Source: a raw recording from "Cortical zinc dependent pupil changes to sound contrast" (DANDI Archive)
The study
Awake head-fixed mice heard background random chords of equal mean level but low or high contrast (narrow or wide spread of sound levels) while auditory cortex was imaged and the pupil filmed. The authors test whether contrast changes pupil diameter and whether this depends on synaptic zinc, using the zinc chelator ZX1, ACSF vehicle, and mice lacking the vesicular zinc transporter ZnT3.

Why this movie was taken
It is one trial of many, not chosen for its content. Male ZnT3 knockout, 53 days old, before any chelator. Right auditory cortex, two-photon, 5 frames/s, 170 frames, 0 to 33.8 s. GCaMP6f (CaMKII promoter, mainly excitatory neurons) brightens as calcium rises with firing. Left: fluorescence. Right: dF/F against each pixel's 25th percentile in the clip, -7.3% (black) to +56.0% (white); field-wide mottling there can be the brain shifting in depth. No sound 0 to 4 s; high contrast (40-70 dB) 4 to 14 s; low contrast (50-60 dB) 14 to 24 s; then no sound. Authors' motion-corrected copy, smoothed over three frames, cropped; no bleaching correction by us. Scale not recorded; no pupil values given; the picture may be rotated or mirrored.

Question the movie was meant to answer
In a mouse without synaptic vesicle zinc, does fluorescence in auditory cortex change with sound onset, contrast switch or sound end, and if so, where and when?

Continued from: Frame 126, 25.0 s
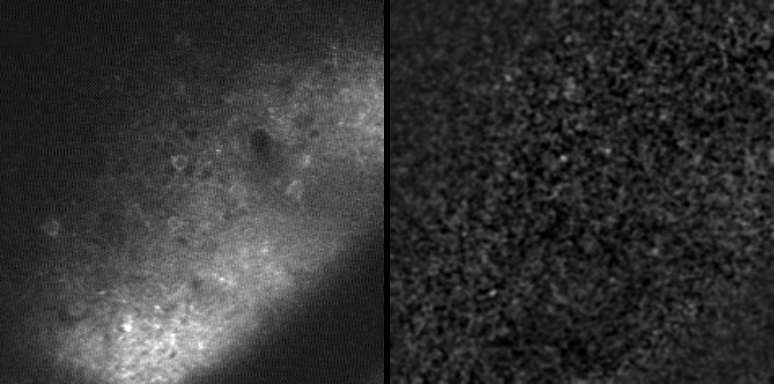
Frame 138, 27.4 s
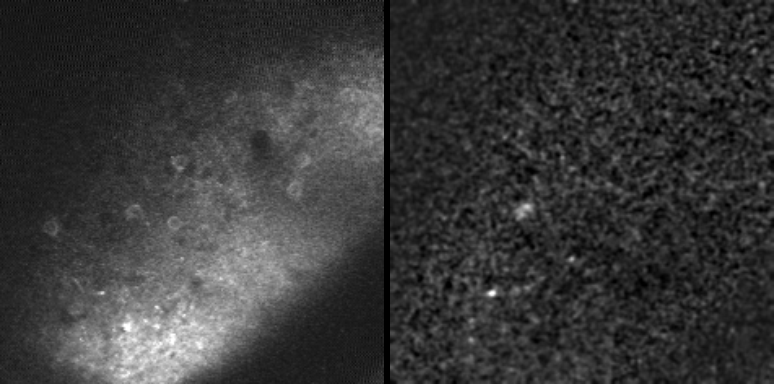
In the silence after sound, the excitatory population first stays low and then shares a small calcium rise. Neuropil dF/F holds about 2% below baseline through 26.6 s, then climbs across nearly the whole labelled field to about 1.7% above it by 27.4 s, while the tissue pattern stays steady. Starting nearly 3 s after sound end, this looks more like a spontaneous or arousal-linked change than an offset response.

The mid-field neuron that burst earlier is active within it. Its soma gains about 20% dF/F at 25.8 s, largely loses it by 26.2 s, then returns as a clear ring about 30% above baseline at 27.4 s. A few spikes best explain this, though a neighbouring soma's ring and a fine streak, probably a process, also come back into view at 27.4 s, so slight movement in depth may add to it.

A pinpoint beside this soma, at the spot that lit during the first burst, stays bright from 25.8 to 26.6 s while the soma dims, then fades by 27.4 s. Local calcium entry in a spine or bouton is possible. Farther into the labelled band, another probable process brightens gradually from 26.2 s, changing from a short streak to a compact spot, so the plane may be sliding along it.

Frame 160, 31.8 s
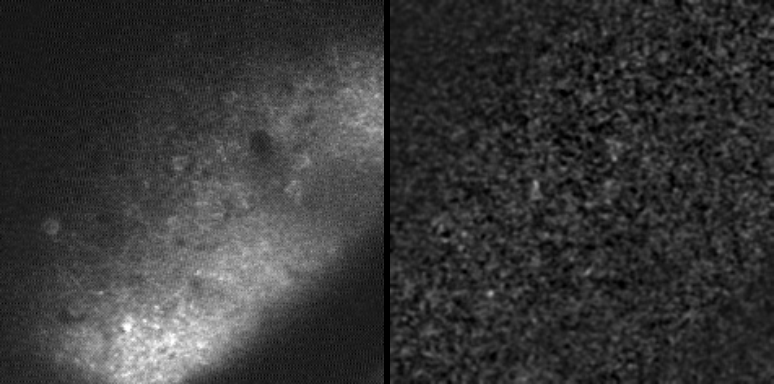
The mid-field neuron probably fires again in the silence, and the small shared calcium rise around it lasts a few seconds before the population settles. Its soma peaks at 27.6 s about 45% above baseline, as large as its first burst of the trial, falls below 10% by 28.2 s, returns as a ring at about 24% near 28.6 to 28.8 s and is nearly gone by 29.6 s. Repeated brief firing followed by calcium clearance fits this. The tissue pattern shifts only slightly near 28.0 s, so depth movement is a weaker explanation. Neuropil stays about 2% above baseline from 27.4 s to nearly 30 s, then eases to about 1%. This comes too late to be called an offset response.

The compact spot in the brighter neuropil, probably a process, peaks with the soma at 27.6 s, elongates briefly at 28.2 s, and declines slowly, with about 20% dF/F left at 29.6 s. Calcium clearance or a slide out of the plane would both fit.

Near the vessel, a short curved process appears faintly at 30.4 s, and a slight neuropil elevation at 31.0 s is gone by 31.8 s. By then a small mid-field streak shows modest dF/F while the outlying soma fills in, so neither change is convincing firing.

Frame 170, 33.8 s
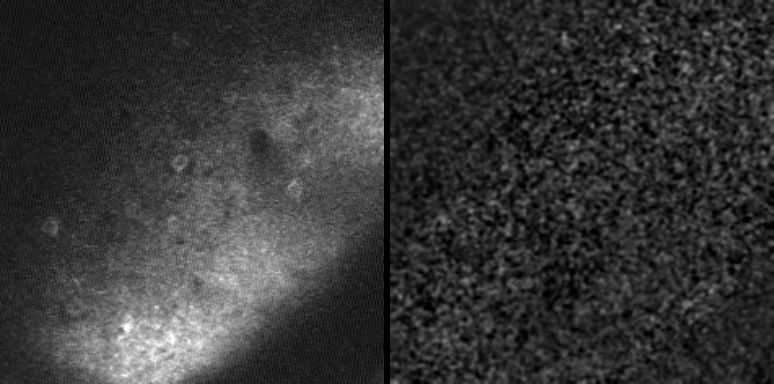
The excitatory population ends the trial quiet: neuropil dF/F stays within about 2% of baseline to 33.8 s, almost 10 s after sound end, and no soma has a clear transient.

The main activity is a pinpoint beside the brightest neuropil, at the site of the earlier compact spot. It is already faintly raised at 31.8 s, peaks near 33.2 s and is gone by 33.8 s, while a weaker spot farther into the band is visible from 32.8 to 33.4 s. Local calcium entry in a bouton, spine or dendrite could explain either, but so could a process drifting through the plane. The mid-field soma's ring sharpens by 33.8 s without a matching dF/F gain, which favours depth movement there. The grainier last frame may partly reflect less smoothing at the clip's end.

Across this trial, nearly all convincing somatic bursts came from one mid-field neuron, in silence as well as in sound; one other cell fired once, at sound onset. The broadest shared rise followed the contrast drop by about 1 s, but a smaller one came in silence, so no response locked to onset, contrast switch or offset is established. One trial without controls cannot attribute that to missing vesicular zinc.

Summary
Excitatory neurons in auditory cortex take in calcium when they spike, and GCaMP6f reports it in somata, dendrites and axons. Normally, sound-evoked glutamate release drives these cells, while inhibition, adaptation and synaptic zinc adjust their gain (PMC5876454); this knockout lacks vesicular zinc.

Here most cell bodies stayed quiet in both silence and sound. One mid-field neuron probably fired nearly all the somatic bursts: in silence (0.6-1.0 s and 2.6-3.4 s), after the contrast drop (14.0-16.0 s) and again after sound (27.4-27.8 s). One neuron beyond the vessel brightened once, at sound onset (4.0-4.4 s). A fixed group of processes near the dark margin, probably dendrites, brightened at 14.4-15.8, 17.0-17.2 and 20.6-20.8 s. A different, larger group lit at 24.0-24.6 s as sound ended, including sites that had flashed at 0.4-0.6 s in silence. Neuropil across nearly the whole field rose about 4.5% at 15.0-15.2 s and was back near baseline by 16.2 s; a similar but smaller rise came at 27-28 s in silence. At sound onset and end, neuropil rose in some places and fell or stayed flat in others while the tissue moved.

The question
The movie answers this only partly. Fluorescence changed near all three transitions, but no response locked to any of them is established. At onset (4.0-4.4 s), one soma beyond the vessel rose within about 0.2 s of the sound, and neuropil around it gained up to 6%, but the tissue was shifting from 3.8 s. At the drop to low contrast, the mid-field soma and several processes began to rise within about 0.2 s, and a field-wide neuropil rise peaked about 1 s later with little displacement. This is the broadest change in the trial, though the same neuron burst in silence and a smaller shared rise followed sound. At sound end (24.0-24.6 s), bright processes near the dark margin and patchy neuropil between vessel and margin rose during the largest tissue movement of the clip. In one trial from another knockout mouse, measured the same way, fluorescence rose about 11% across the labelled field at sound onset, so lack of vesicular zinc does not by itself rule out a broad rise at onset, although movement there was not excluded. One trial, without pupil values or matched controls, cannot show reliability or a role for zinc.

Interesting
1. Dendrites may be active without matching activity in the visible somata. At 17.2 s and 20.6 s the same process and spots brightened at fixed sites in steady tissue while visible somata showed no surge. In visual cortex, tuft and soma calcium of layer 5 cells are strongly coupled (PMC6974354), so the parent soma may simply lie outside the plane. Confidence is moderate that the calcium is real, low about its source. Fast volumetric imaging with a calcium-independent red label would trace the branches.

2. Sound start and end may move the animal or change its arousal. The two strongest tissue shifts came at about 4.0 s and 24.4 s, each beginning near or just before the transition, with none as strong at 14 s. In other work, sounds can trigger whisker twitches resembling those that come with small body movements (PMC13326863). Two coincidences give low to moderate confidence. Aligning face video, running, pupil and image displacement across many trials would test this.

3. Firing may be concentrated in very few neurons, with one cell giving nearly all the bursts. The field-wide neuropil rise at 15 s shows that this cell can also be active along with wider input, so it is not simply independent of the population. Weak tuning of the other cells, strong inhibition or undetected spikes could explain their silence. I am fairly confident for this trial only. Tone mapping, repeated trials and simultaneous electrophysiology in knockout and wild-type mice would distinguish these.

